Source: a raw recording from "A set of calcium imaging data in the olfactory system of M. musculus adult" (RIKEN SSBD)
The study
In vivo two-photon GCaMP imaging at several levels of the adult mouse olfactory system, comparing activity during nasal airflow (natural breathing, artificial sniffing or continuous flow) and during odors at several dilutions.

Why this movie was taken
It is one trial of a concentration series that includes guaiacol and acetophenone mixtures and blanks. A living, tracheotomized mouse is given a mixture containing guaiacol, 1:900 (from the file label; proportions unknown), with artificial sniffing, one cycle per 0.6 s (inferred). GCaMP3 reports calcium in mitral/tufted cells, inferred to be dendrites in glomeruli. Both panels show the same 509 x 24 µm strip, 0.66 µm per pixel. Top: gray fluorescence, lightly smoothed. Bottom: dF/F against the 48-53 s mean, 4 µm blur: black no change, red +30%, yellow +80%, white +150% or more, blue -25%, cyan -50%. 207 frames, 0.106 s apart, each the mean of 3 scans, cover 48.0-69.8 s of a 73 s recording. Odor onset, about 55 s, is inferred from other signals in the series; its end is unknown. There is no motion or bleaching correction, and detector offset is not subtracted.

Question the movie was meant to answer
Does calcium in different parts of the strip change around the odor, where, when and in which direction, and does it follow the sniff cycle?

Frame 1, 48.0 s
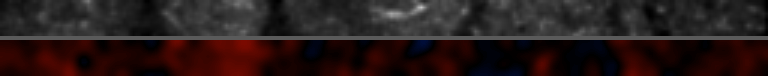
The strip crosses the input layer of a living mouse's olfactory bulb, where mitral and tufted cells send apical dendrites into glomeruli. Each glomerulus gathers axons from sensory neurons that express one odorant receptor type. Those axons excite the dendrites by releasing glutamate, while periglomerular and other local interneurons restrain them. GCaMP3 reports the resulting calcium, slowly enough to blur individual spikes. Textured domains separated by dark gaps fit dendritic tufts divided by unlabelled cells or vessels; one domain, about 70 µm wide and bounded by two gaps, has the size of a mouse glomerulus (median about 78 µm, PMC12686850). The bright arc in the middle of the strip is probably a strongly labelled dendrite or cell edge.

Because the mouse breathes through its trachea, the pump alone draws air through the nose. The trial can therefore ask which glomeruli the guaiacol-containing mixture excites or suppresses, and whether they follow each 0.6 s sniff.

The odor is still about 7 s away, so the bulb is in its airflow-only state. Calcium in that bounded domain sits slightly above its own baseline mean, by roughly 10%, whereas most other dendrites lie within about 5% of theirs. This could be sniff-driven input, since airflow itself can excite sensory neurons, or spontaneous activity; one frame cannot separate them.

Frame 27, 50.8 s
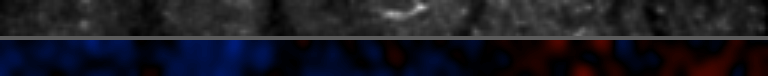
Airflow alone already paces the dendrites at the sniff rate. Calcium in the bounded domain crests at 48.5, 49.1, 49.8 and 50.3 s and falls between, to a low near 50.7 s, swinging about 5-10% either side of its mean. Its first elevation was one crest of this cycle. The domain past it and the dendrites beyond the bright arc cycle at the same 0.6 s pace, with those beyond the arc cresting about 0.1 s before the bounded domain. Tufts around the arc stay within about 3% of their mean.

Sensory input driven by the pump would do this: sensory neurons respond to pressure changes as well as odor (PMC8007577), and glomeruli can differ in how strongly and how early they respond. Input timing or local inhibition could set the small lag. A laser fluctuation or movement of the whole tissue should also modulate the territory around the arc, and it barely cycles, so these are unlikely causes, though local depth movements cannot be excluded. Nothing has yet risen or fallen lastingly.

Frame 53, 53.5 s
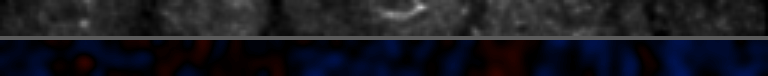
The dendrites keep following the airflow, about 1.5 s before the expected odor, and no domain has shifted lastingly. The bounded domain crests near 51.0, 52.2, 52.7 and 53.4 s, and dendrites beyond the arc near 50.9, 52.1, 52.7 and 53.3 s, mostly a little earlier. The crest due near 51.5 s is feeble in both, so the drive, or the bulb's response to it, varies from sniff to sniff. Swings stay within about 10% of the mean.

The tuft territory holding the bright arc, which otherwise hardly follows the sniff, makes one brief rise of its own, to about 7-9% at 51.5 s and gone by 52.0 s. As it fades, dendrites beyond the next gap sink to about 9% below their mean. Activity that stops at a gap fits glomeruli with separate sensory input, rather than a laser fluctuation across the field. Because the next sniffs bring no second rise there, this looks more like a spontaneous burst, or one unusually effective sniff, than regular airflow drive.

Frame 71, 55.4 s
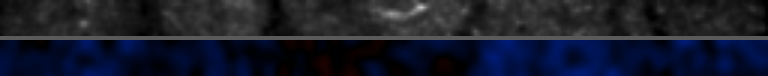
The dendrites continue their sniff cycle, and the expected odor onset has produced no distinct response by 55.4 s. Beyond the bright arc, calcium crests at about 10% above its mean at 53.8 s, 5% at 54.5 s and barely 1% at 55.0 s. The bounded domain crests about 0.1-0.2 s later, at 53.9 s and, after a weak crest near 54.4 s, at 55.2 s. Its rise at 55.2 s while dendrites beyond the arc are already falling is this usual lag, as expected if sensory input or local inhibition is timed differently in different glomeruli.

The tufts around the arc stay within about 4% of their mean, so none of these swings is larger than those already seen under airflow. The dip of 8-9% beyond the arc at 55.3-55.4 s equals that region's earlier deepest trough, so it does not by itself show suppression. The odor may not yet have reached the epithelium, or the sniff that carries it may only now be starting.

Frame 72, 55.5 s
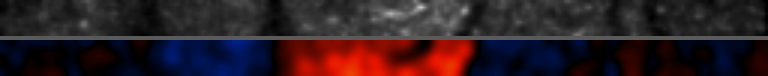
The tuft territory holding the bright arc now probably begins its odor response. Within about 0.1 s, its calcium goes from near baseline to roughly 20-30% above it, almost throughout and right up to the gaps on both sides. Tufts sharing excitation from one set of sensory axons would rise together like this. At about 130 µm wide, the territory could be one large glomerulus or two adjacent ones with similar input.

The neighbours do not join in: the bounded domain sits about 8% below its mean, as low as its pre-odor troughs, and dendrites beyond the arc are returning toward baseline, so their dip at 55.4 s looks more like an ordinary trough than lasting suppression. Such selectivity argues against a laser fluctuation. The arc itself changes little, perhaps because it is a separate structure or shifted slightly in focus.

The timing, about 0.5 s after inferred onset, fits odor arriving with a sniff, and the rise is already more than twice this territory's largest under airflow alone. One frame cannot show that it lasts.

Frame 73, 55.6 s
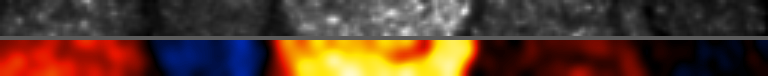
The tufts around the bright arc are now strongly excited, so the probable odor response is confirmed in size. Their calcium climbs in about 0.1 s from 20-30% to roughly 80-110% above baseline, well beyond any pre-odor cycle, and still stops at the gaps. GCaMP3 responds slowly, so so steep a rise implies many mitral/tufted dendrites driven almost together, probably by a synchronous volley from sensory axons during one sniff. The arc rises less, consistent with a separate structure.

The domain on the far side of the bounded one now joins, going from baseline to about 26%. It starts roughly one frame later, perhaps through weaker or later receptor input; airflow alone never lifted it above about 8%, so this is probably odor too. Dendrites beyond the arc rise to about 8%, still within their airflow range.

The bounded domain between the two risers lies about 10% below its mean, just past its deepest pre-odor trough. Interneurons driven by the active glomeruli could be suppressing it, but so small an excess could still be an ordinary trough.

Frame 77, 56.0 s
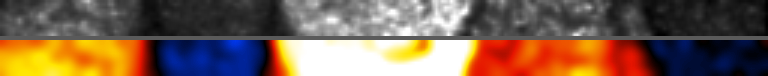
The odor response now recruits a third group of tufts and grows in two steps. After the first surge, calcium around the bright arc levels off near 110% until 55.8 s, then climbs again to about 150% above baseline by 56.0 s. At that second step, the domain beyond the bounded one rises from about 37% to 67%, and dendrites just beyond the arc jump from roughly 14% to 43% in one frame. The two steps are about 0.4-0.5 s apart, so the second is probably the next sniff's volley of sensory input adding to calcium not yet cleared, though a later phase of the first, such as excitation relayed by external tufted cells, could contribute.

The bounded domain misses both steps. It sinks to about 13-14% below baseline and skips the crest its airflow cycle should have brought near 55.8 s. Missing a crest while its neighbours surge looks more like inhibition, probably by local interneurons, or lost sensory drive than an ordinary trough. Tufts beyond the last gap change by less than about 5%.

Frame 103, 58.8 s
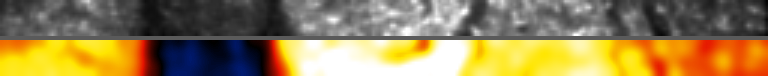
The odor response now settles into a sustained plateau that every sniff re-drives, and it recruits a fourth group of tufts. In the domain beyond the bounded one, calcium crests near 56.2, 56.8, 57.4, 58.0 and 58.6 s, swinging between about 65% and 100% above baseline. Tufts just beyond the arc swing between about 80% and 120% in nearly the same rhythm, and the arc territory dips only slightly below 150%, the top of the measured range. Each crest is probably a fresh volley of sensory input, added to calcium that GCaMP3 has not finished reporting.

Tufts beyond the last gap begin to rise near 56.3 s, about 0.7 s after the arc territory, and build over three sniffs to crests near 50%. Their crests, at 57.0, 57.6 and 58.3 s, fall roughly 0.2 s after the arc territory's, although before odor they followed the airflow about 0.1 s earlier than the domain beyond the bounded one. Less sensitive receptors, or slower relayed excitation, could give both the late start and the late phase.

The bounded domain stays about 12% low, easing to 6-9% by 58.7 s. Its sniff swing shrinks to a ripple of about 2%, so it loses drive as well as level; inhibition by interneurons or reduced sensory input would do this.

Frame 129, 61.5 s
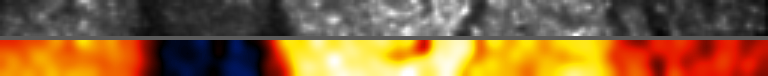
The odor-excited tufts keep following each sniff while their excitation slowly weakens. The arc territory's troughs sink from about 130% at 58.9 s to 120% at 60.1 s and 95% at 61.3 s, and by 61.0 s its crest no longer reaches 150%. The domain beyond the bounded one holds crests of 90-97% through 61.0 s, and tufts just beyond the arc crests near 115%, so the decline is strongest around the arc. Sensory neurons adapting to continued odor, growing inhibition or falling odor concentration could each weaken the drive.

The last cycle differs. After the trough at 61.3 s, the crest due near 61.5 s reaches only about 55% in the domain beyond the bounded one and 75% just beyond the arc, against 90% and 113% one sniff before. That sniff probably brought little odor.

Tufts beyond the last gap cycle between about 30% and 50%, cresting roughly 0.2 s after the arc territory, so a shared laser fluctuation is unlikely. The bounded domain eases from about 10% below baseline to around 4%, as its neighbours weaken; this fits inhibition driven by them, but the change is small.

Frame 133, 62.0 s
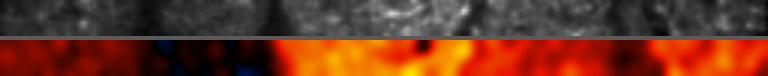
The odor-driven excitation now collapses in most tufts, as if their sensory input has suddenly weakened or stopped. Calcium falls frame after frame, from about 110% to 50-55% above baseline around the bright arc, from 75% to 27% just beyond it, and from 54% to 14% in the domain past the bounded one. All go far below the troughs of the preceding sniffs. Halving in 0.4-0.5 s is plausible for GCaMP3 and calcium clearance once firing drops, so odor offset is a good candidate.

Tufts beyond the last gap instead rise from about 28% to 46% by 61.9 s, then slip to 38%, while a narrow strip beside them falls to about 10%. These tufts have been cresting after the others in every sniff, so this is probably their usual delayed crest, and their drive outlasts that of the rest. A shared laser or bleaching loss could not do this.

The bounded domain climbs to about 10% above baseline by 61.7 s, then returns near it by 62.0 s. Its suppression has lifted, as expected if its neighbours drove it, though the size is that of an ordinary pre-odor crest.

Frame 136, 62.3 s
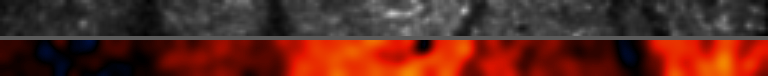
The bounded domain now returns to activity as its neighbours quieten. Its calcium, near baseline at 62.0 s, climbs across nearly the whole domain to about 14% above by 62.3 s, roughly one sniff after its crest at 61.7 s. Airflow-driven input, no longer masked by inhibition from the neighbouring glomeruli, would explain this; the crest is only slightly above the largest pre-odor one, near 10%, so true rebound excitation is not shown.

The other tufts keep losing calcium, to about 35% around the arc and 14% just beyond it, and the domain past the bounded one reaches baseline. The arc territory's fall merely slows near 62.2 s, when its next sniff crest was due. A full sniff without a rebound strengthens the case for odor offset, with residual calcium and GCaMP3 signal decaying.

Tufts beyond the last gap, the latest to be recruited, still cycle, from 38% to 27% and back to 35%. Their drive therefore probably continues, perhaps through slower-clearing odor or release from inhibition, since passive decay should only lower them.

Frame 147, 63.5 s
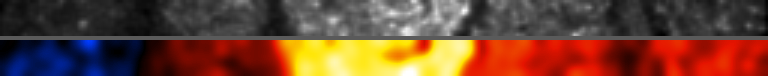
The arc territory is suddenly excited again, on the sniff schedule but after missing one crest. Its calcium bottoms near 32% above baseline at 62.5 s, reaches about 78% by 62.7 s and 100% by 62.8 s, stopping at both gaps, then dips to about 70% at 63.2 s and crests again near 95% at 63.4 s. Two crests 0.6 s apart mean that repeated sniffs drive it, not one burst. Either odor is still being sampled there, or its removal excites these tufts; in other work, about 2% of glomerular regions respond at odor offset (PMC3578271). These frames cannot separate the two.

The other tufts diverge. Those just beyond the arc bottom near 9% at 62.6 s, then climb to about 30% by 63.5 s, while those beyond the last gap cycle between about 25% and 45%. The domain past the bounded one sinks 7-8% below baseline and loses most of its sniff swing, probably through inhibition or lost input.

The bounded domain cycles between about 2% below baseline and 14% above. It escapes suppression despite its highly active neighbour, so arc-driven inhibition alone cannot readily explain its earlier dip.

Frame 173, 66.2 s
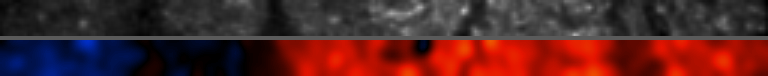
The arc territory's second excitation fades sniff by sniff rather than simply decaying, so a weakening drive probably continues. Its crests fall from about 95% above baseline at 63.4 s to 85% at 64.1 s, 70% at 64.6 s, 61% at 65.2 s and 52% at 65.9 s, with troughs between them ending near 25% at 66.2 s. Earlier it halved in 0.5 s, so indicator clearance alone would neither take this long nor rebound every 0.6 s. Lingering odor or renewed airflow input could supply each volley.

The bounded domain crests with it, swinging from about 5% below baseline to 12-16% above. Moving in step with the arc territory, it more likely shares sniff-timed input than receives inhibition from it.

The domain past the bounded one stays 5-10% low throughout and hardly cycles. Lasting several sniffs after excitation, this fits post-response inhibition or reduced input; slow focus drift remains possible. Tufts just beyond the arc cycle between about 25% and 40%, cresting about 0.1 s after the arc territory, and those past the last gap later still, with crests falling from about 38% to 30%. The tufts thus return to rest independently.

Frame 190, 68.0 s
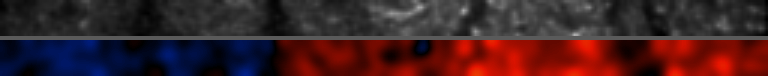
The arc territory goes on cresting with each sniff while its odor-driven calcium drains away. It reaches about 37% above baseline at 66.5 s, 28% at 67.0 s and 25% at 67.7 s, with troughs of about 19%, 15% and 13% at 66.8, 67.4 and 68.0 s. Each sniff probably still triggers a volley of sensory input, from lingering odor or airflow itself, on a shrinking residual.

The bounded domain swings with it, from about 5% below to 10% above baseline, supporting shared sniff timing. Tufts beyond the last gap crest at 66.6, 67.2 and 67.9 s, lagging by 0.1-0.2 s, so that they are often high while the arc territory is falling. A laser fluctuation could not produce such staggered crests; sniff-linked tissue movement could still contribute a little.

Tufts just beyond the arc cycle as well, between about 17% and 38%, with crests about 0.1-0.2 s after the arc territory's. Different input timing or local circuitry probably sets this order. The domain past the bounded one stays about 6-8% low except for a brief return to baseline at 67.7 s.

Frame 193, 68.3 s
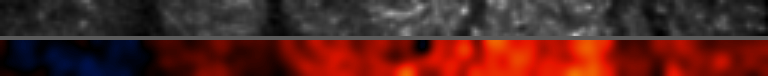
The next sniff probably drives a fresh volley into the mitral/tufted dendrites, and the tuft groups answer in turn. The arc territory rises first, from about 13% at 68.0 s to 22% above baseline by 68.2 s, and the bounded domain goes from 5% below baseline to 7-9% above. This high follows those near 66.5, 67.0 and 67.7 s by about one sniff, as sniff-locking requires.

Tufts just beyond the arc dip to about 20% at 68.1 s and then climb to 34% by 68.3 s, still rising as the arc territory levels off. Tufts beyond the last gap bottom later, at about 9% at 68.2 s, and are only now recovering to 16%. The order repeats that of the preceding sniffs, so it probably reflects stable differences in sensory input timing or local circuitry rather than chance variation.

The domain past the bounded one eases from about 6% to 3% below baseline, as it did at 67.7 s, so weak sniff input may ride on its suppression. Sniff-linked focus movement could still add to these swings.

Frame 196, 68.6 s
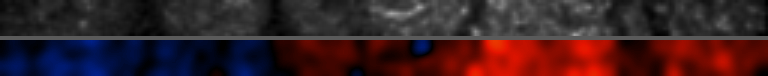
The dendrites now enter the trough after that sniff's volley, and it falls on schedule. The arc territory drops from about 22% above baseline at 68.3 s to 8% by 68.6 s, while the bounded domain goes from about 9% above to 4% below. Lows near 66.8, 67.4, 68.0 and now 68.6 s are one sniff apart, so these tufts continue to follow the airflow cycle.

The decline is staggered. Tufts just beyond the arc reach 37% at 68.4 s before easing to about 24%, and those past the last gap peak near 24% at 68.4 s, hold at 68.5 s, then slip to 15%. This lag of 0.1-0.2 s could come from later sensory input or slower clearance.

The bounded domain's dip need not mean inhibition, because its reference averages over whole sniffs. The domain past it returns to about 6% below, so its suppression persists. A spot at the arc's edge stays somewhat below baseline as the tufts around it rise and fall, which suggests a slight lasting change of position or focus there.

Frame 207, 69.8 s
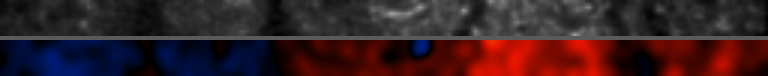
The bulb ends this sequence paced by airflow, with the odor response not fully cleared. Two more sniff cycles pass. The arc territory is high at 68.9 s and again at 69.5 s, at about 16%, and low at 69.2 and 69.8 s, at about 5-8%, continuing the 0.6 s spacing. The bounded domain crests with it, swinging from about 4% below its mean to 10% above, so nothing lasting from odor is evident there.

Tufts just beyond the arc peak near 35% at 69.0 s and reach their low, about 15%, at 69.4 s, while those past the last gap are low at 68.7 and 69.4 s and crest near 22% at 69.1 s. This repeats the lag of roughly 0.1-0.2 s, probably from later sensory input or different local circuitry.

Tufts just beyond the arc stay about 15-35% above baseline, suggesting continuing drive or slow drift. The domain past the bounded one touches baseline at 69.5 s, then returns to about 6% below, so sniff input rides on its remaining suppression. The dark spot at the arc's edge persists at every phase, and the arc itself has shifted by about 0.3 µm since the start, so a slow drift of the tissue is more likely there than a local fall in calcium.

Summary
In this glomerular strip, mitral/tufted dendrites combine excitation from sensory axons with local inhibition, and GCaMP3 reports the resulting calcium. From 48 to 55 s, airflow alone makes most tuft domains rise and fall by up to 10% every 0.6 s; the territory around the bright arc hardly follows. At 55.5-55.6 s that territory surges, stopping at the gaps. The domain past the bounded one and the tufts just beyond the arc follow by 56.0 s, and those past the last gap from 56.3 s. For about 6 s each sniff re-drives this excitation. The bounded domain meanwhile stays mostly 5-14% below baseline and loses most of its sniff swing, probably through interneuron inhibition or lost input.

Most excited tufts collapse from 61.5 s, but the arc territory surges again at 62.6-62.8 s and fades sniff by sniff. The domain past the bounded one turns to mild suppression. Tufts just beyond the arc stay 15-35% above baseline at the end, so recovery is incomplete.

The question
Yes. Calcium changes around the expected odor, and the direction depends on place: four tuft groups rise (55.5-57 s, most until 61.5 s), while the bounded domain falls. One riser later drops 5-10% below baseline. Sniff-following is present throughout, at 0.60 s, in all four rising groups during the odor and in most domains before it. A blank trial of the same strip shows the same small airflow cycle but no odor-time surge. A weaker dilution and two acetophenone-mixture trials raise and lower the same domains, so this pattern is not specific to guaiacol. Onset is inferred, odor offset unknown, and slight movement is uncorrected; inhibition is not measured directly.

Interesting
1. Odor changes when in the sniff each group peaks. Before odor, tufts past the last gap crest about 0.1 s before the domain past the bounded one; during odor they crest nearly 0.2 s after it, and the delay outlasts the odor. The weaker dilution repeats this and the blank does not. Input timing, inhibition or slow relayed excitation could cause it. Confidence is high for the shift, low for the cause. Record pump phase, and image sensory-axon calcium or glutamate alongside the dendrites.

2. The arc territory surges again at 62.6-62.8 s, after missing one sniff. None of the three other odor trials examined shows this. It could be an off-response (about 2% of glomerular regions in other work, PMC3578271) or odor lingering at the nose. I am confident of the surge, not its meaning. Repeat this dilution, record odor concentration at the nose and vary odor duration: an off-response should move with offset.

3. The domain past the bounded one switches from excitation to 5-10% suppression after 62.5 s. It dips similarly after all four odor trials and not after the blank, so slow focus drift alone is unlikely. Delayed inhibition or reduced airflow-driven input, perhaps from adapted sensory neurons, could explain it. Block GABA receptors locally while imaging sensory-axon calcium.

